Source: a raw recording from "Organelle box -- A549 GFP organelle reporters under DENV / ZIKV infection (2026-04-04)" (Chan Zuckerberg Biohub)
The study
Live A549 human lung adenocarcinoma cells, each well carrying one GFP-tagged organelle marker, were imaged in 3D every 6 h on a spinning-disk confocal, either uninfected or infected with Dengue or Zika virus. For this marker there is one well per condition, with 9 fields each.

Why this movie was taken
It is one field of the Zika well (D3), one of many collected to follow organelle markers under infection; it was not chosen for what it shows. Left: GFP-tagged EDC4, a P-body marker, as a maximum projection that may not span the whole cell depth (gamma 0.7, fixed contrast; the brightest parts can saturate). Right: label-free phase, one plane, reconstructed from brightfield. 0.352 µm per pixel. Five frames, at 0, 6, 12, 18 and 24 h after the first; filming began a few hours after virus was added, and the dose is not given. No channel reports which cells are infected. Cells can move, divide or detach unseen between frames. Bleaching, drift and focus are uncorrected. Fields of one well may overlap and are not independent replicates.

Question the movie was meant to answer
Do the EDC4-GFP signal and the cells' appearance in phase change over 24 h in the Zika-infected well, and if so how, compared with uninfected and Dengue wells?

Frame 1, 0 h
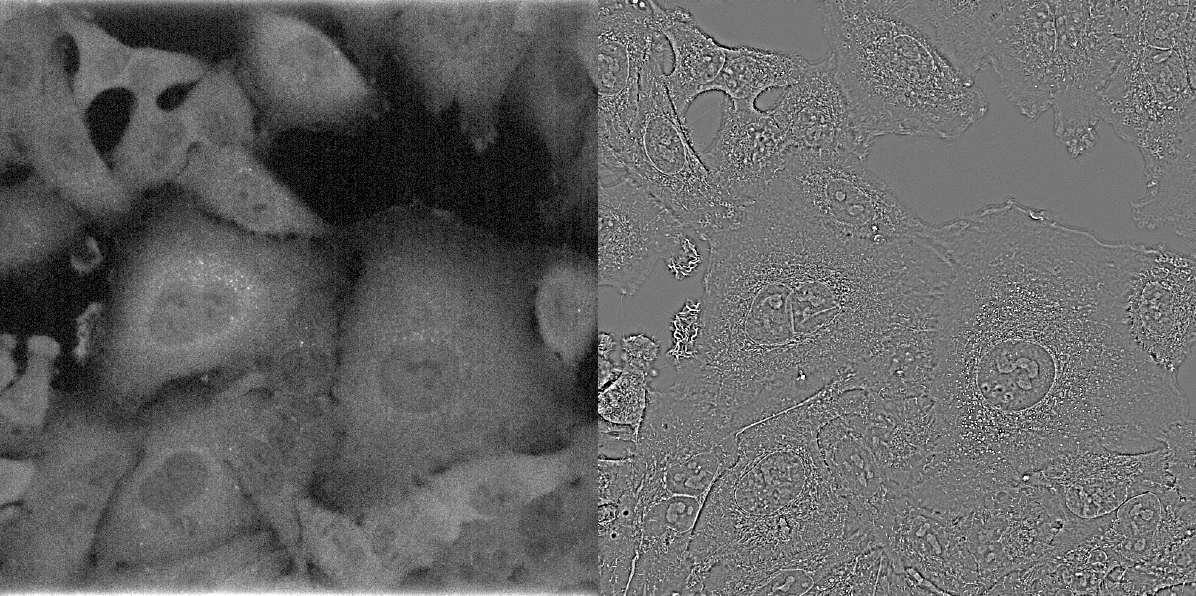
These A549 lung carcinoma cells carry GFP on EDC4, a scaffold that holds the decapping enzyme DCP2 and its activator DCP1 together [PMC9987799]. Decapping exposes an mRNA's 5′ end to the exonuclease XRN1. EDC4 exchanges between dispersed cytoplasmic complexes and P-bodies, small RNA–protein condensates that hold decay factors and repressed mRNAs. Zika replicates its RNA on remodelled ER membranes, and in other work flaviviruses stall XRN1 and disrupt P-bodies [PMC3939463]. The experiment asks whether EDC4 condensation and cell structure change as infection proceeds.

At this early stage, most EDC4 is dispersed: the cytoplasm is evenly hazy, nuclei are dimmer, and only some cells show a few faint puncta. The clearest cluster surrounds the nuclear region of one large, spread cell, with a fainter arc beside the nucleus of a giant neighbour; these are probably P-bodies, though the signal is weak and noisy. The cells differ greatly in size. The giant cell has one nucleus about 27 µm across with prominent nucleoli, and the spread cell appears to hold two nuclei pressed together, so both are probably polyploid. Phase shows granular perinuclear cytoplasm and thin margins bordering open space. A few crumpled bodies beside one gap are probably dying cells or remnants. Similar bodies are present in uninfected and Dengue fields at this time, so they do not point to Zika, and nothing here identifies infected cells.

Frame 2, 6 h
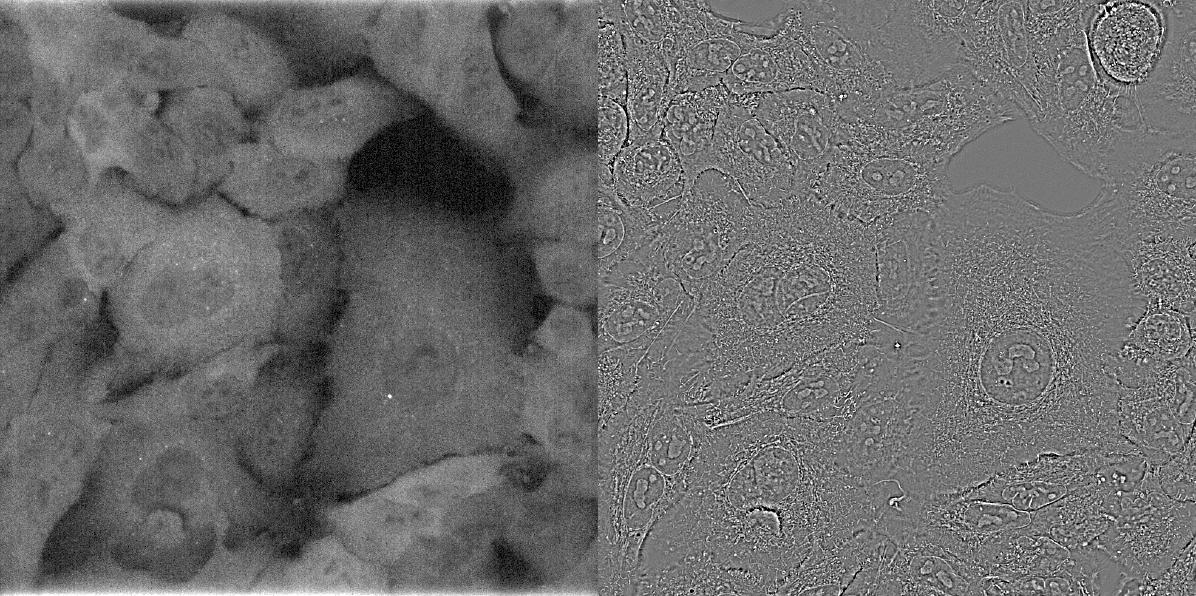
Over these six hours the cells behave like a healthy, growing A549 culture. They spread and migrate into the open space, which shrinks from about 13% to 3% of the field, and the largest remaining gap lies beside the giant cell. Division may add to this, but none was caught. One cell has rounded into a granular sphere about 25 µm across, tethered by fine retraction fibres. It is probably entering mitosis, though EDC4 shows no dark chromosome plate to confirm it, and early detachment or death would look similar in one frame.

EDC4 remains mostly dispersed. The large spread cell, now closely bordered by neighbours, keeps only a few faint perinuclear puncta of its earlier cluster, while its cytoplasmic haze holds its level. Its P-bodies may have partly dissolved, perhaps as more mRNA was translated or as infection dispersed their components. They could also have moved out of the projected depth; bleaching is a weaker explanation, since it should dim the haze as well. The giant cell has gained one bright punctum, so condensation is not lost everywhere. The crumpled remnants are gone, either detached or covered. Nothing yet points specifically to Zika.

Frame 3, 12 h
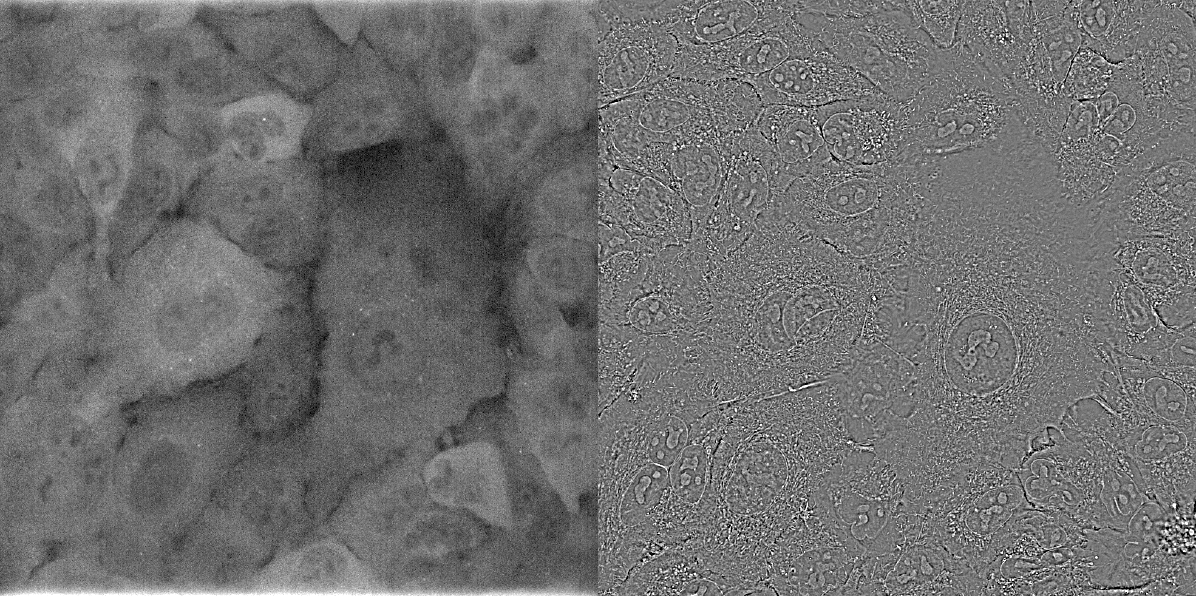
The giant cell has closed most of the remaining gap by extending a thin lamella into it. The former opening now carries a dim EDC4 haze that fades toward the leading edge, and only a dark sliver persists beneath the neighbour above. Such a flat sheet holds little cytoplasm, so its dimness reflects thickness more than EDC4 loss. Spreading on this scale requires working actin and adhesion, so this cell is not visibly failing.

EDC4 still sits mostly in the dispersed pool. The giant cell keeps a handful of small puncta near its nucleus, with no clear gain since 6 h. The large spread cell's perinuclear puncta weaken a little further while its haze stays bright, which fits slow dissolution of its P-bodies better than bleaching. One compact cell with a lobed nucleus and coarse granules packed beside it has a bright punctum over its nuclear region. Its brighter haze could mean thicker cytoplasm or higher expression.

The rounded cell is gone. It may have divided or detached; about four nuclei clustered nearby could belong to one multinucleate cell, perhaps after a failed division, or to overlapping neighbours. A coarse granular body at the edge may be a dying cell. No change is clearly Zika-specific.

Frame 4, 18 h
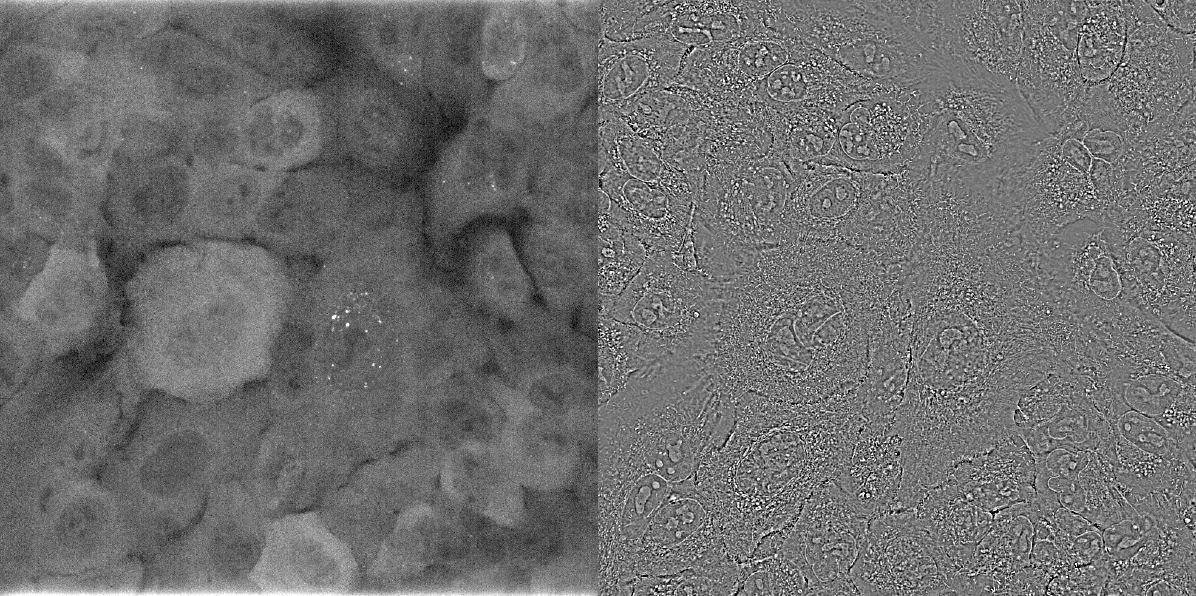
The giant cell sends more EDC4 into condensates: a few small puncta have become a cluster of bright ones of uneven size around and over its nucleus, and the signal in puncta rises nearly fivefold. Its haze is unchanged, so only a small share of its EDC4 has moved. They are probably P-bodies, grown as more mRNA left translation and joined decay factors. Stress, infection or a cell-cycle change could each cause this. Puncta moving into the projected depth could add to it, but bleaching would work against it. Smaller clusters appear in a few other cells. One is an oval, contracted cell near the top edge. Another is the cell with clustered nuclei, which stay tightly grouped, so it is probably multinucleate. The shift is therefore not unique to the giant cell, yet most cells stay diffuse. This is not the field-wide P-body loss reported in some flavivirus work, and these cells' infection status is unknown.

The large spread cell does the opposite. Its faint puncta are no longer detectable, completing a decline since 0 h, and it has withdrawn its lower-left extension into a compact, scalloped outline, consistent with a change in adhesion or contractility. Its haze persists and its paired nuclei look intact, so this is not clearly death.

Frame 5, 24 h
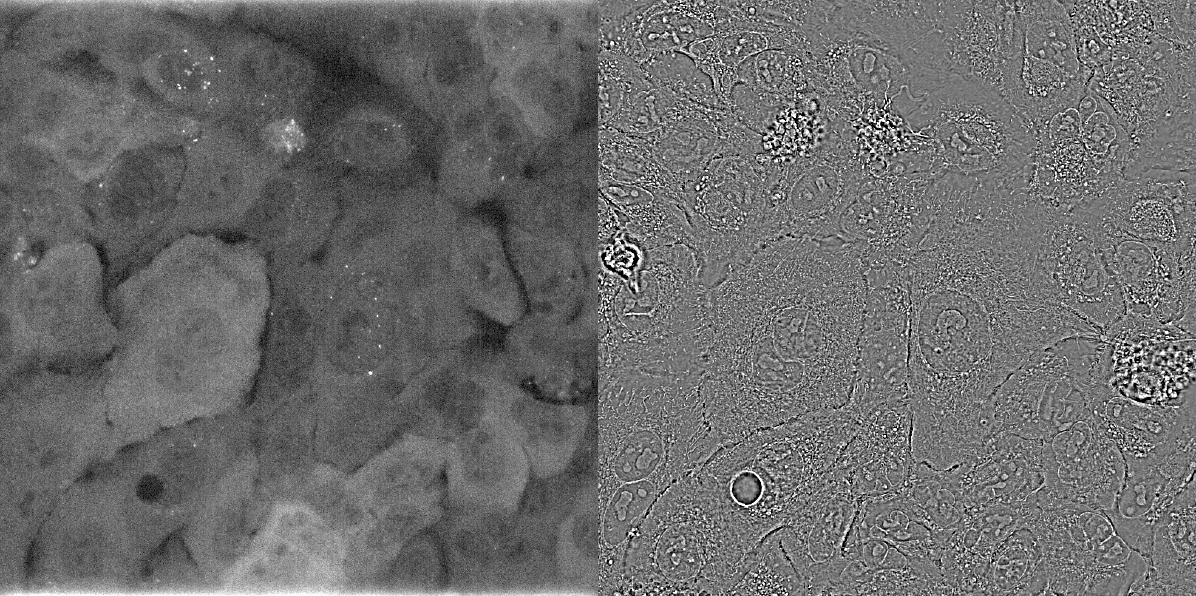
Several cells now appear to be dying. Phase shows three coarse, blebbed or granular masses and one crumpled body, where there was mostly intact monolayer at 18 h. This fits apoptotic breakdown, and Zika could be the cause, though in other work apoptosis of infected A549 cells was reported around 48 h [PMC8835863], and crowding or imaging stress could also kill cells. Two uninfected fields show no comparable masses at this time. One mass carries dense EDC4 clumps and lies where the compact cell with the lobed nucleus stood, so it is probably that cell. Shrinkage would concentrate the protein, and dying cells often autofluoresce, so these clumps need not be P-bodies.

The giant cell's condensates have only partly receded: about half the punctate signal remains, still twice the 12 h level, unless some puncta left the projected depth. A cell near the top edge now holds a fresh-looking cluster, and several other cells carry a few. Outside the dying masses, puncta are more numerous than at any earlier frame, so P-body assembly is spreading to more cells, though unevenly.

The large spread cell has re-extended its lower-left side without regaining visible puncta, so its withdrawal was reversible remodelling. Below it, another cell holds a smooth sphere about 9.5 µm across that excludes EDC4, probably a large vacuole. Zika causes ER-derived vacuoles in other work [PMC6971992], but one vacuole proves little.

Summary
EDC4 moves between a dispersed cytoplasmic pool and P-bodies, condensates in which decapping factors gather with untranslated mRNA. Here the dispersed pool dominated throughout.

At 0 h only some cells held faint puncta, mainly the large, apparently binucleate spread cell. From 0 to 12 h the cells spread and migrated, and the giant cell extended a thin lamella into the last major gap, which requires working actin and adhesion. One cell rounded at 6 h, but its fate is unknown. The spread cell's puncta faded step by step while its haze did not, so they probably dissolved or left the projected depth rather than bleached.

At 18 h the giant cell formed bright puncta around its nucleus, with no loss of haze, and smaller clusters appeared elsewhere, including in a probably multinucleate cell. Meanwhile the spread cell lost its last visible puncta and retracted. By 24 h the giant cell's punctate signal had halved, other cells had gained puncta, and the spread cell had re-extended. Several coarse, blebbed masses then suggested dying cells, one of them probably a compact, EDC4-bright cell seen at 12 and 18 h. P-body assembly therefore varied between cells and over time, and most cells stayed diffuse.

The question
Partly. Within this field, both signals change. Puncta outside dying masses fell from about 31 at 0 h to 17 at 12 h, then rose to 36 and 50 at 18 and 24 h. In phase, a gapped culture becomes continuous by 12 h, then four probable dying bodies and one vacuole-like sphere appear at 24 h.

A few other fields allow a limited comparison. From 12 to 24 h puncta spread to more of the area in this field and in a second Zika field, whereas two uninfected and two Dengue fields showed no similar rise. At 24 h the second Zika field also had several blebbed masses and EDC4-free cavities. The Dengue fields had a few coarse masses, and the uninfected fields had none. Gap closure and growing density occurred in every condition. One uninfected field contained a strongly punctate cell throughout, so P-body-rich cells do not require infection.

Late condensation and cell death therefore go with the Zika well in this small sample. There is one well per condition, only two Zika fields were compared, and no channel marks infection, so well effects, stress and limited projection depth remain alternatives. Zika as the cause is unproven.

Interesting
1. The giant cell condensed EDC4 at 18 h although its haze was dimmer than the spread cell's, which lacked visible puncta. The most punctate cells in an uninfected field and in the other Zika field also had unusually dim haze. Local RNA supply or partner proteins, rather than EDC4 amount alone, may set condensation. Confidence is low to moderate, because thickness affects haze and puncta stand out more over a dim one. Test with minute-scale 3D imaging, DCP1A and viral-RNA staining, and cycloheximide, which should dissolve P-bodies.

2. A smooth sphere about 9.5 µm across that excludes EDC4 appears at 24 h in a cell below the spread cell. It could be a macropinocytic or ER-derived vacuole, or the remnant of an engulfed cell; at 6 h a rounded body with a dark crescent lay in this area, but continuity is unproven. Exclusion is fairly clear, origin is not. Test with dextran, ER and LAMP1 markers.

3. The giant cell's nucleus stays about 26–29 µm across where its outline is clear, but its nucleoli change: a chain of lobes at 0–12 h becomes one curved body at 18–24 h. Nucleolar fusion, altered ribosome production or a focus shift could explain this. Confidence is low. Test with 3D imaging, fibrillarin and viral-antigen staining, with density-matched controls.

